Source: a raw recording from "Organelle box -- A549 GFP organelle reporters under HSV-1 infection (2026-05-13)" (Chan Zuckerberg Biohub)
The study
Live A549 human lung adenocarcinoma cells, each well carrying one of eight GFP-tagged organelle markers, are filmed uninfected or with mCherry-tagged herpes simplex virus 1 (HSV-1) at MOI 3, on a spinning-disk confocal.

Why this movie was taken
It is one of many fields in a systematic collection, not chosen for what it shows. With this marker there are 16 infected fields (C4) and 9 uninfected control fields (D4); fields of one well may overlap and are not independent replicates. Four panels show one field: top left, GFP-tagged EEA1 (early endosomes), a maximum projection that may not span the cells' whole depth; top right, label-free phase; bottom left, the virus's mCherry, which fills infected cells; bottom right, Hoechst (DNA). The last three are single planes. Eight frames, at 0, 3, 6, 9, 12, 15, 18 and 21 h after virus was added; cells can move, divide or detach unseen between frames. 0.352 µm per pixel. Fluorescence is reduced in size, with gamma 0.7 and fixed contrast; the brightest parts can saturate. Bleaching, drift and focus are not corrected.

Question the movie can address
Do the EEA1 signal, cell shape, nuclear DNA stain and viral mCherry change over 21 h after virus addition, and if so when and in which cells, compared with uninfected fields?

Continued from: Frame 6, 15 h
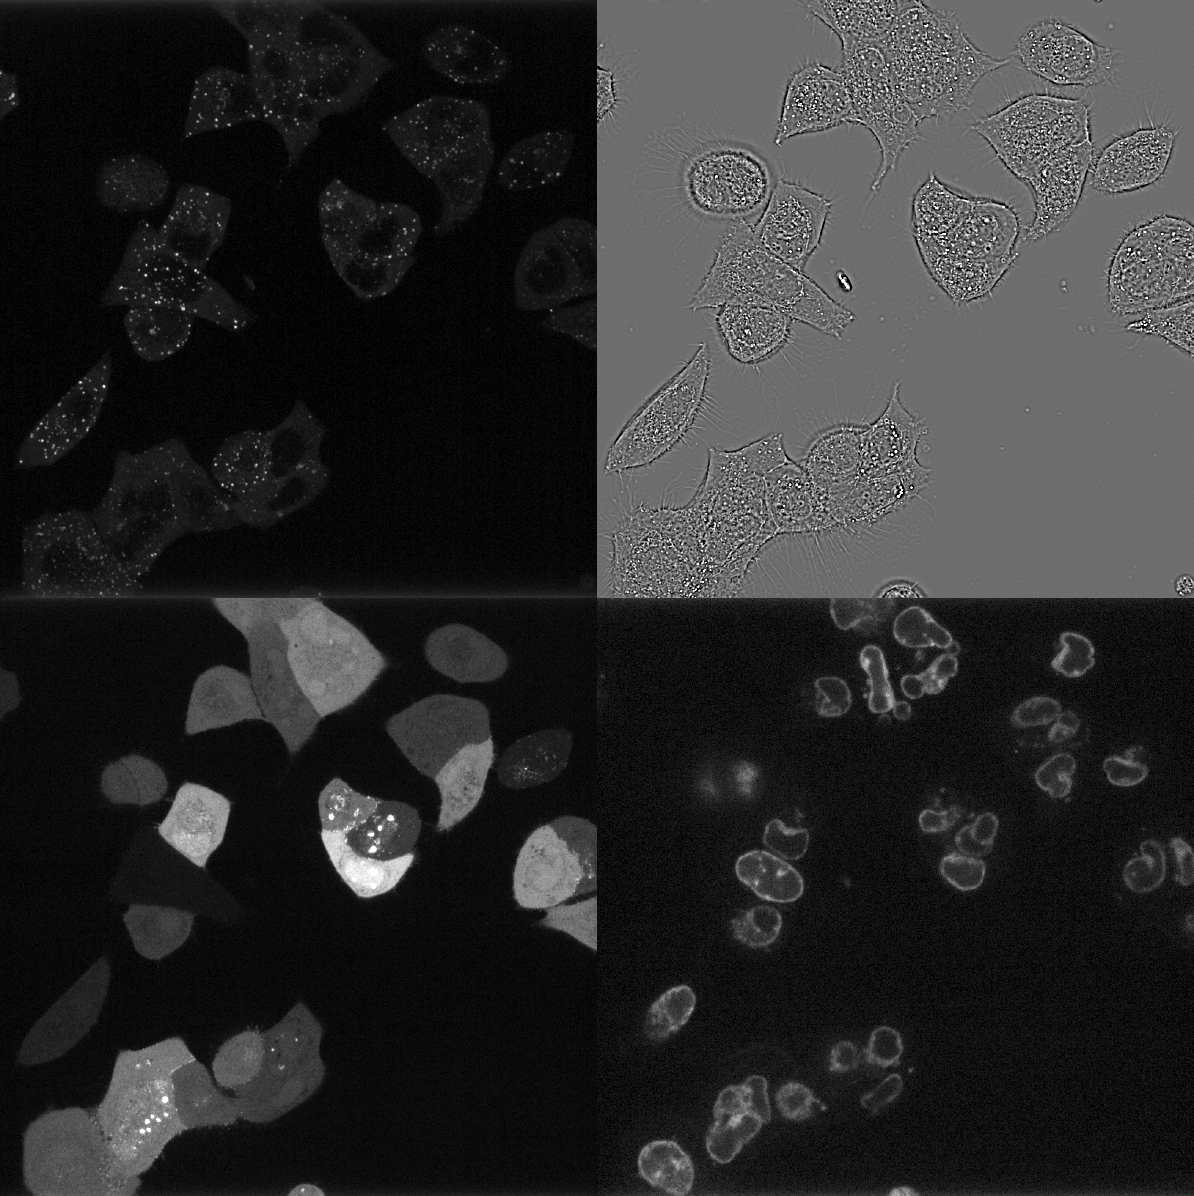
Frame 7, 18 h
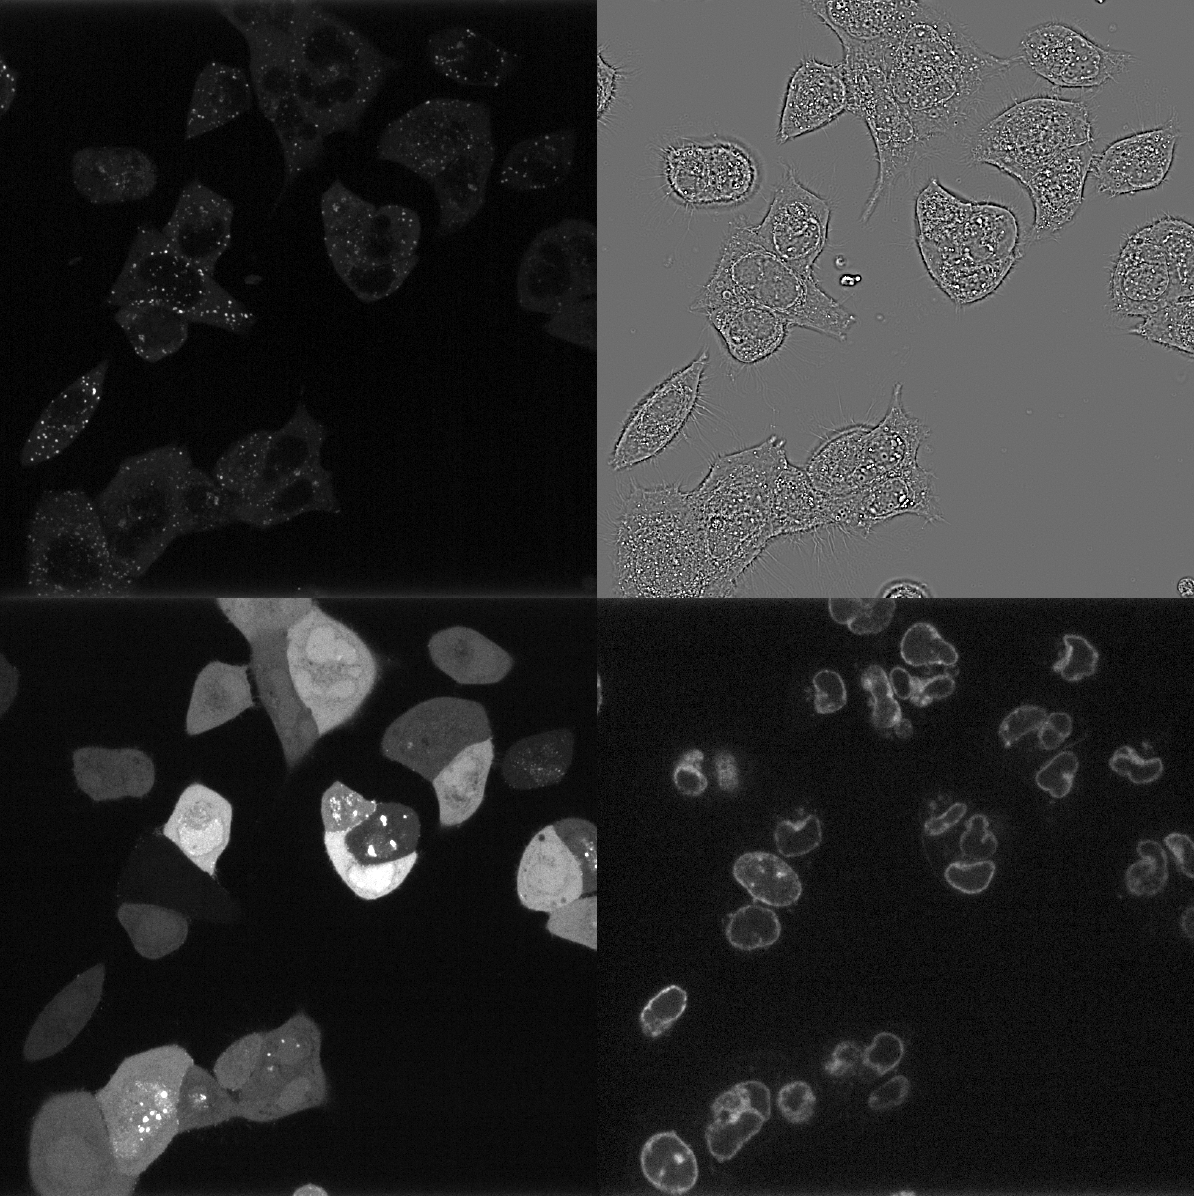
The nuclear concentration of mCherry that began in a few cells by 9-12 h has become more marked. The large upper cell's several nuclei or lobes stand out from its cytoplasm, by about a quarter, as do those of the small cell beside the mCherry-poor one and the crescent cell, which is close to saturation. Selective import or retention of the tagged protein could explain this; loss of the nuclear barrier would tend to even out mCherry instead. Larger mCherry bodies persist, and a new cluster sits near the nucleus of a small lower-island cell.

Rounding has partly reversed in the upper-left pair, whose two nuclei are back in focus, one ring-like. Their seam is no longer visible, so late fusion is possible. Their mCherry levels had nearly converged before the seam went, however, so even signal is no proof of fusion, and overlap could hide the seam.

EEA1 puncta now fade in both mCherry-positive members of the left trio yet stay bright in their mCherry-poor neighbour and the spindle cell, both weak reporters. Across the field, though, mCherry level does not rank the cells: the small mCherry-rich cell of the trio still holds many dim puncta, whereas the large mCherry-rich cell at the right has almost none. Infection stage, rather than reporter brightness, may set the loss. The mCherry-poor nucleus looks grainier, but its interior is still as clear as at 15 h and the nucleus is larger, so it remains an infected nucleus rather than one returning to normal.

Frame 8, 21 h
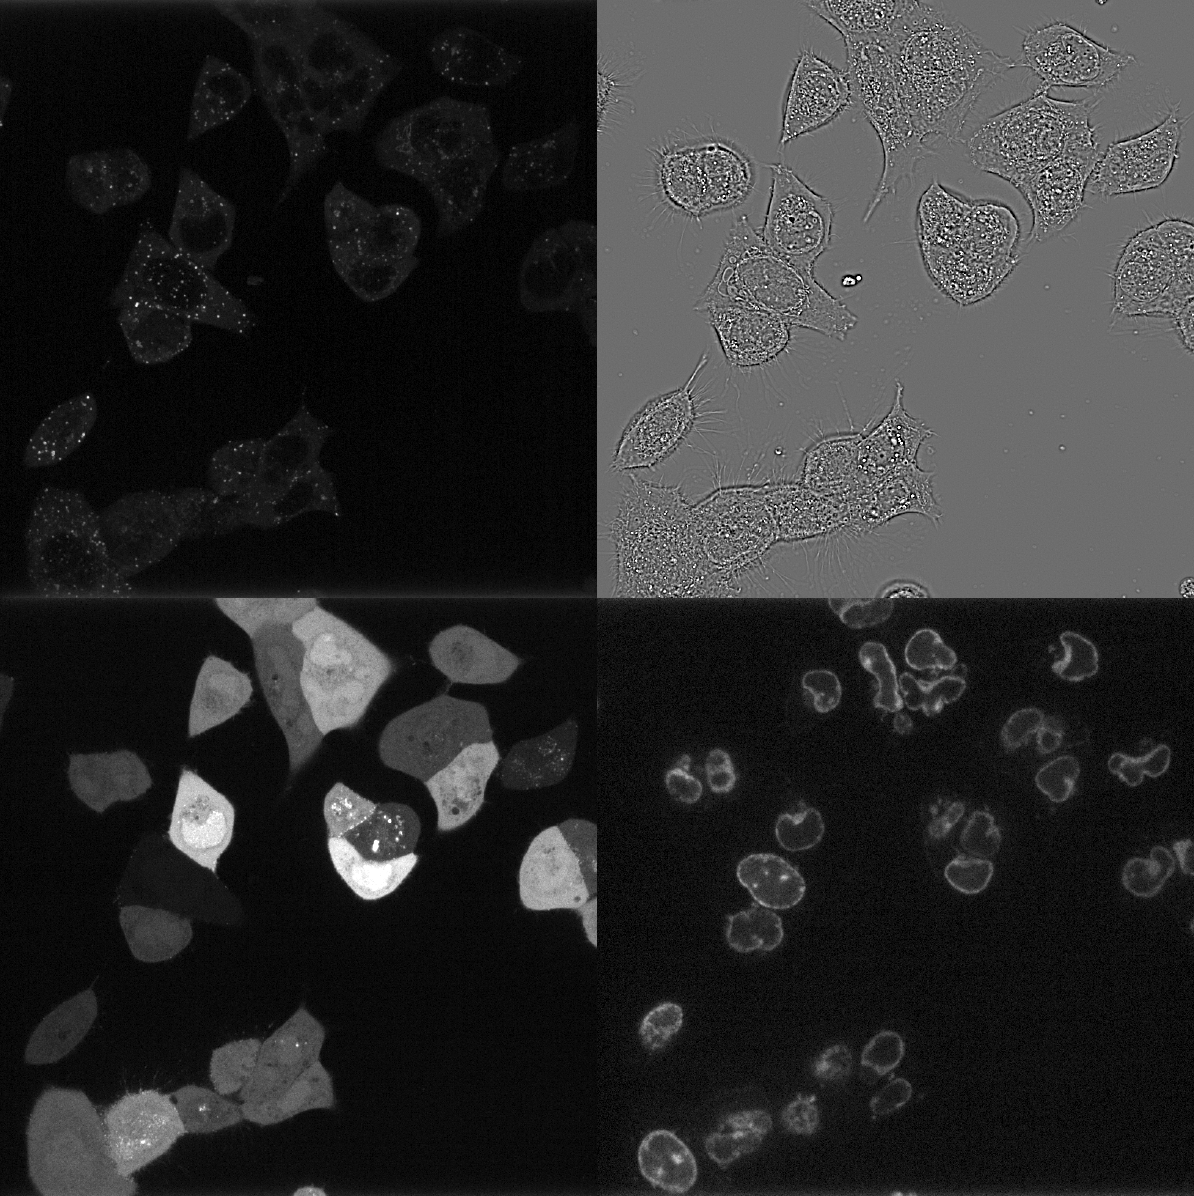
Infection has reached a late plateau without visible cell lysis: most cells hold steady mCherry and remain attached. The clearest change is in adhesion. The mCherry-rich lower-island cell has pulled in to a compact shape, leaving fine fibres, and the spindle cell has shortened, so cytoskeletal remodelling continues cell by cell. mCherry still concentrates in the nuclei of the crescent cell and the small cell of the left trio. Dark, vacuole-like spaces are clearer in the bright cell of the right-hand pair, possibly swollen membrane compartments.

The crescent cell's dark neighbour now shows one large mCherry body and many small ones, so the steady merging I suggested at 15 h is doubtful; bodies may fragment or move through the focal plane.

EEA1 puncta remain brightest in the mCherry-poor and spindle cells. The upper-left pair keeps only about ten clear puncta, as at 15 and 18 h, against about 34 at 12 h, so its loss has lasted. The field now holds about 14 puncta per 1,000 µm² of cell, a fifth of its starting density, while uninfected fields end at 74-79. The dim cytosolic EEA1 haze, in contrast, stays within the control range, which suggests that endosomal recruitment falls more than the tagged protein itself. The mCherry-poor cell's reporter has crept up to about three times background and its nucleus keeps a chromatin rim, with an area of about 400 µm², so it is almost certainly infected but slow.

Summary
EEA1 tethers incoming vesicles on early endosomes, so its puncta report endosomal recruitment. At 0 h these A549 cells form a cohesive island full of puncta, with textured nuclei and no mCherry. By 3 h the cells pull in and loosen, and by 6 h the island has broken into small groups, with rounded cells and one in mitosis, the only clear one in this movie. Reporter expression starts unevenly: one cell is bright at 6 h, most show mCherry by 9 h and nearly all by 12 h, at very different levels. Hoechst meanwhile shifts from textured ovals to rims with cleared interiors, in some cells at 6 h and in about three quarters of nuclei from 12 h, as expected if viral replication compartments push chromatin outward (PMC6832731). mCherry bodies appear from 6 h in one lower-island cell and build up from 9 h; nuclei become mCherry-rich in some cells from 9-12 h. EEA1 puncta become sparser and dimmer, unevenly, falling to about a fifth of their starting density. Rounding is often reversible, and most cells stay attached at 21 h without visible lysis.

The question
Yes, for this field, with limits. All four signals change, and three uninfected fields do not follow. Uninfected cells keep spreading, divide throughout and show no mCherry; their measurable nuclei rise from 23-38 to 31-48, against 21 to 22 here. Shape changes first: cells retract by 3 h and cover 0.39 of the field at 6 h, against 0.64 at 0 h, before most show mCherry. mCherry follows at 6-12 h. Hoechst rims are clear from 12 h, in 72-83% of nuclei against 7-23% in controls; overall Hoechst dimming occurs in both and is not viral. EEA1 puncta drop from about 69 to 29 per 1,000 µm² at 12 h and 14 at 21 h, while controls stay at 66-80, so bleaching does not explain the loss. Two other infected fields behave alike. The EEA1 loss is not simply graded with mCherry: weak reporters such as the mCherry-poor and spindle cells keep the brightest puncta, but some bright cells also keep dim ones. Retraction, thickness and focus may contribute. One well of each kind means that a well or handling difference can't be fully excluded.

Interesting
1. The crescent cell's dimmer neighbours gather large mCherry bodies (9-21 h), as do some lower-island cells (from 6 h). EEA1 is not enriched at them at 12-21 h. They could be viral protein aggregates, assembly sites or material taken up from a neighbour. The bodies are clear; their identity is not. Lysosome and capsid markers, electron microscopy, and co-culture with unlabelled cells would test this.

2. The mCherry-poor cell turns on weak reporter at 12 h, rising to about three times background by 21 h, as its chromatin moves to the rim and its nucleus grows from about 280 µm² at 9 h to 400 µm², yet it keeps bright EEA1 puncta. It is probably infected late or slowly, so endosome loss may need a later stage. I'm fairly confident of the infection and less so of the reason, from one cell. Staining for ICP4, ICP8 and late proteins, plus viral DNA detection, would decide.

3. mCherry becomes nuclear-enriched early in some cells (9 h in the crescent cell, 12 h in the large upper cell) and more marked by 18 h, although others stay even. The tagged protein may be imported or retained there. I'm fairly confident of the pattern, but single planes could exaggerate it. Identify the fusion, then use z-stacks, nuclear bleaching and nuclear-transport inhibitors.

